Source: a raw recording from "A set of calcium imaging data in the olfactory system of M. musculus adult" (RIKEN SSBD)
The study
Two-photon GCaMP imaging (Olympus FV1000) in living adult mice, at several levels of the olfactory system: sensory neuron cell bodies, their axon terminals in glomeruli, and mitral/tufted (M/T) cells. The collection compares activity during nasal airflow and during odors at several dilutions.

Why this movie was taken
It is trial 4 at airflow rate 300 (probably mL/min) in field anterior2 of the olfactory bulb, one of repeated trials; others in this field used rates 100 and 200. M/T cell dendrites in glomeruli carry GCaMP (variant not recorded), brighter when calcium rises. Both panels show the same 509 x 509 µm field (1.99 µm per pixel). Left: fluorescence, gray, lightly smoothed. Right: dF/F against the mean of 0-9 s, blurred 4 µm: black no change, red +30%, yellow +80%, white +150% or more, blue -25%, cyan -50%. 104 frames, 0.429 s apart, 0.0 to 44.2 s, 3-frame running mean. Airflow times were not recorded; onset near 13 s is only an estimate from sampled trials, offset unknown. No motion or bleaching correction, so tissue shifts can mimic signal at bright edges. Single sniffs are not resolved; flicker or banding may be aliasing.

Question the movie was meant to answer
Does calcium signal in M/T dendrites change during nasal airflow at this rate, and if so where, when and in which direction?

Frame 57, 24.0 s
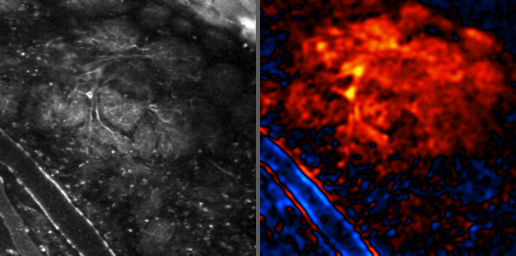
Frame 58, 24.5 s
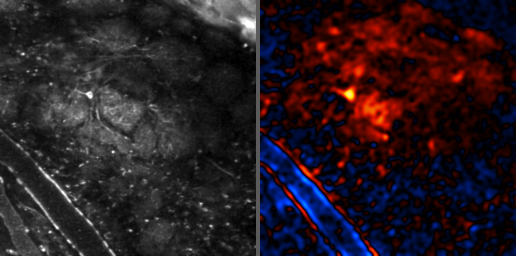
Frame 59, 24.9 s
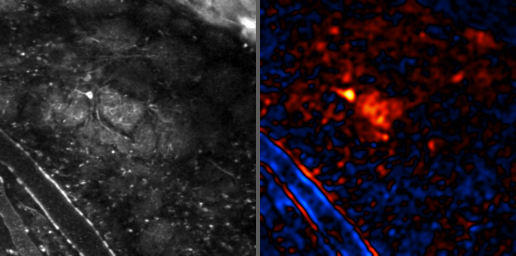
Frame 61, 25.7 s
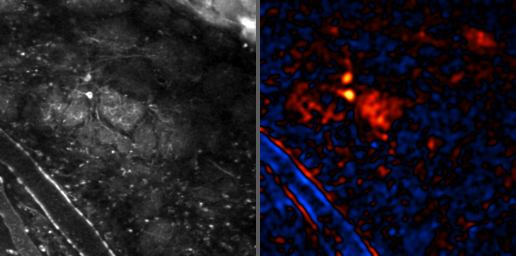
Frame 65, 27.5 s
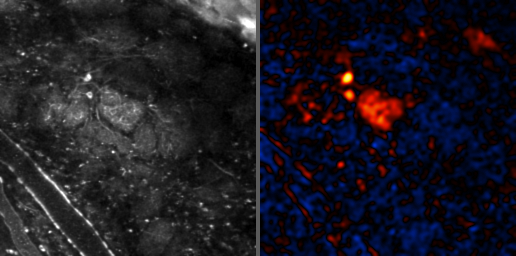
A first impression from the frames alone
One glomerulus has a second, slowly building response after its neighbours shut off. The tuft peaks briefly near +70% at 14.6 s and drops to about +32% by 16.3 s. It stays near that level through the shutdown, eases to about +23% at 25.7 s, then climbs to about +35% at 28.7 s and falls only after 31.3 s, with flickers to about 42 s. A climb that begins about 2 s after neighbours go silent fits neither GCaMP decay nor a fast, one-step release from inhibition. Inference: late sensory input, slow disinhibition or recurrent dendritic glutamate excitation. Long-lasting M/T depolarization is known from other work, but here it is strongest in a glomerulus that responded only moderately to the drive. The notes say the persistence recurs in other 300 trials; the dip and re-rise should be tested separately.

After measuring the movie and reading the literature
One glomerulus brightens again after nasal airflow stops
When a stream of air through a mouse's nose stops, most nearby glomeruli go dark within about a second, but in all five trials opened at the two higher flow rates one large glomerulus stayed partly lit or faded and then brightened slightly again about 3-6 s later, for a reason these movies cannot show.

First, what is missing. No sensory-axon movie of this field, breathing trace, valve signal, z-stack or drug test exists here, so the cause is untested. All trials come from one field.

The observation holds. In 5 of 5 trials at rates 300 and 200 the large central tuft gains about 0.1 dF/F between 25-26 s and 28-30 s while its surround falls; the single trial at 100 is marginal. In the main movie it goes from +0.25 at 25.7 s to +0.40 at 28.7 s. Neighbours collapse in about a second, so indicator decay cannot explain a rise.

Several results limit it. Against 400 discs spread over the field, the rise is unmatched at 200 but beaten by 7, 2 and 19 discs at 300. A wider window hides it in 2 of 3 trials at 300. Removing 30% of surrounding light erases the dip in 2 of 3 trials at 300, though not the rise, and leaves the dip in both 200 trials. Focus recovers in the same seconds and static puncta brighten by 1-4%, so part of the rise may be optical. Focus alone is unlikely: it cannot raise signal above baseline, and the trial at 100 had the same vessel dimming without the rise.

I had read a texture fit as one set of dendrites replacing another at offset. Held-out pixel groups do not support this: late-preferring pixels show no matching step, onset-preferring pixels also rise again in 5 of 5, and the focus score jumps at offset. I withdraw it. In both 200 trials the tuft falls and then rises 2-3 s later, as the first reader said.

The title 'one glomerulus' is too narrow. Two weaker sites rise at 30-33 s in 6 of 6 trials, and in 3 of 3 trials where they were redrawn without the tested trial. A cell-like spot beside the tuft is nearly off late in flow and rises after offset in 6 of 6.

I favour release from flow-driven inhibition plus slow excitation (about 50%), an inference. Recurrent excitation, late sensory input and focus remain.

Nearest opened work is PMC3578271, with OFF responses of juxtaglomerular cells and 2% of glomerular regions at odor offset. What remains new is odorless-flow offset in M/T dendrites with several seconds' delay. Close-titled persistence papers and the likely source paper could not be opened, so novelty stays provisional.

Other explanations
1. Delayed or recurrent excitation in the glomerulus without disinhibition, about 25%. For: late-preferring pixels hold their level through offset in 300 trials (+0.46 to +0.52, +0.47 to +0.48, +0.61 to +0.63). Against: spot A is nearly off at 24 s.
2. Late sensory input (returning breathing, pressure or temperature change), about 15%. For: three glomeruli with different peak times (about 29-33 s), and two of them rise about as much at 100 as at 300. Nothing direct; no sensory-axon movie of this field.
3. Focus or tissue recovery, about 10% as the main cause of the 0.1 re-rise. For: a static-structure score recovers in the same seconds (main 0.891, 0.942, 0.950, 0.974 at 22-23, 24, 25, 29 s), the defocus is rate-dependent, and static puncta brighten by 0.011-0.045 between the windows, perhaps a third of the main-movie core rise. Against: ring falls; a return to baseline focus cannot lift a signal above baseline, yet tuft, spot A, lower-left and lower-right are all above it; 100_3 has the same vessel dimming (-0.35) with almost no tuft rise. Lateral motion at most 0.4 px.
4. Neighbour bleed-through: explains part of the plateau and, at 30%, the dip in 2 of 3 trials at 300, not the rise.
5. GCaMP decay: rejected; signal rises while neighbours decay in about 1 s.

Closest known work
Nearest opened: PMC3578271. Same: calcium rises at stimulus offset in mouse juxtaglomerular cells (3% of responses) and glomerular regions (2% of 91). Differs: 2-s odor pulses, synthetic dye in mixed neuropil; no build over several seconds in the passages read. Left as new: odorless-flow offset, M/T dendrites, a delayed second rise in a glomerulus that also responded at onset.
PMC8059884 (opened): odor-evoked glutamate on M/T dendrites can rise slowly or return slowly after offset. Same: slow glomerulus-specific dynamics. Differs: odor, glutamate, no second rise in the passages read.
PMC3610170 (opened): sniff bursts at odor offset can mimic offset responses in awake mice; breathing is not recorded here.
PMC8664379 (opened): slow (about 100 ms) currents and glomerulus-wide long-lasting depolarisation in slices; mechanism lead only.
PMC13116878 (opened): airflow drives basal glomerular activity; no offset response in the passages read.
PMC6597857 (opened): clean-air inhalation excites or suppresses some tufted cells.
PMC11908152 (opened): no match for offset terms.
Not openable, titles only: Patterson 2013 odor afterimage, PMC3761593; Matsumoto 2009 persistent mitral discharge; Carlson 2000 long-lasting depolarisations. These could narrow the novelty further.

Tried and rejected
Withdrawn: 'a different dendrite pattern steps up at offset'. The two-template fit did show a step (0.31 to 0.69 in the main movie), but a field-wide focus score jumps in the same second (0.891 to 0.942) and held-out late-preferring pixels show no matching step (+0.46 to +0.52; 200_3 falls +0.32 to +0.22). In that fit the late part does not climb further in 300_2 (0.86 to 0.85), and it dips in both 200 trials (0.33 to 0.22, 0.35 to 0.24), so the dip is not just a hand-over.
Rejected: lateral motion, indicator decay, bleed-through as cause of the rise, global vessel effect (ring, top and lower-right controls do not rise; lower-left control rises 0.03-0.06).
Processing: the display's 3-frame running mean (about 1.3 s), light smoothing and 8-bit gamma cannot be undone; they blur onsets but cannot create a 3-s local rise. Unknown detector offset changes dF/F size, not direction. A blind search for sites also returned regions along the vessel and left edge that only recover toward or near baseline, so such maps contain artefacts.
Spot A as the cause of the tuft signal: untestable; in 300_2 it was +0.88 at 33 s while the tuft was +0.14.

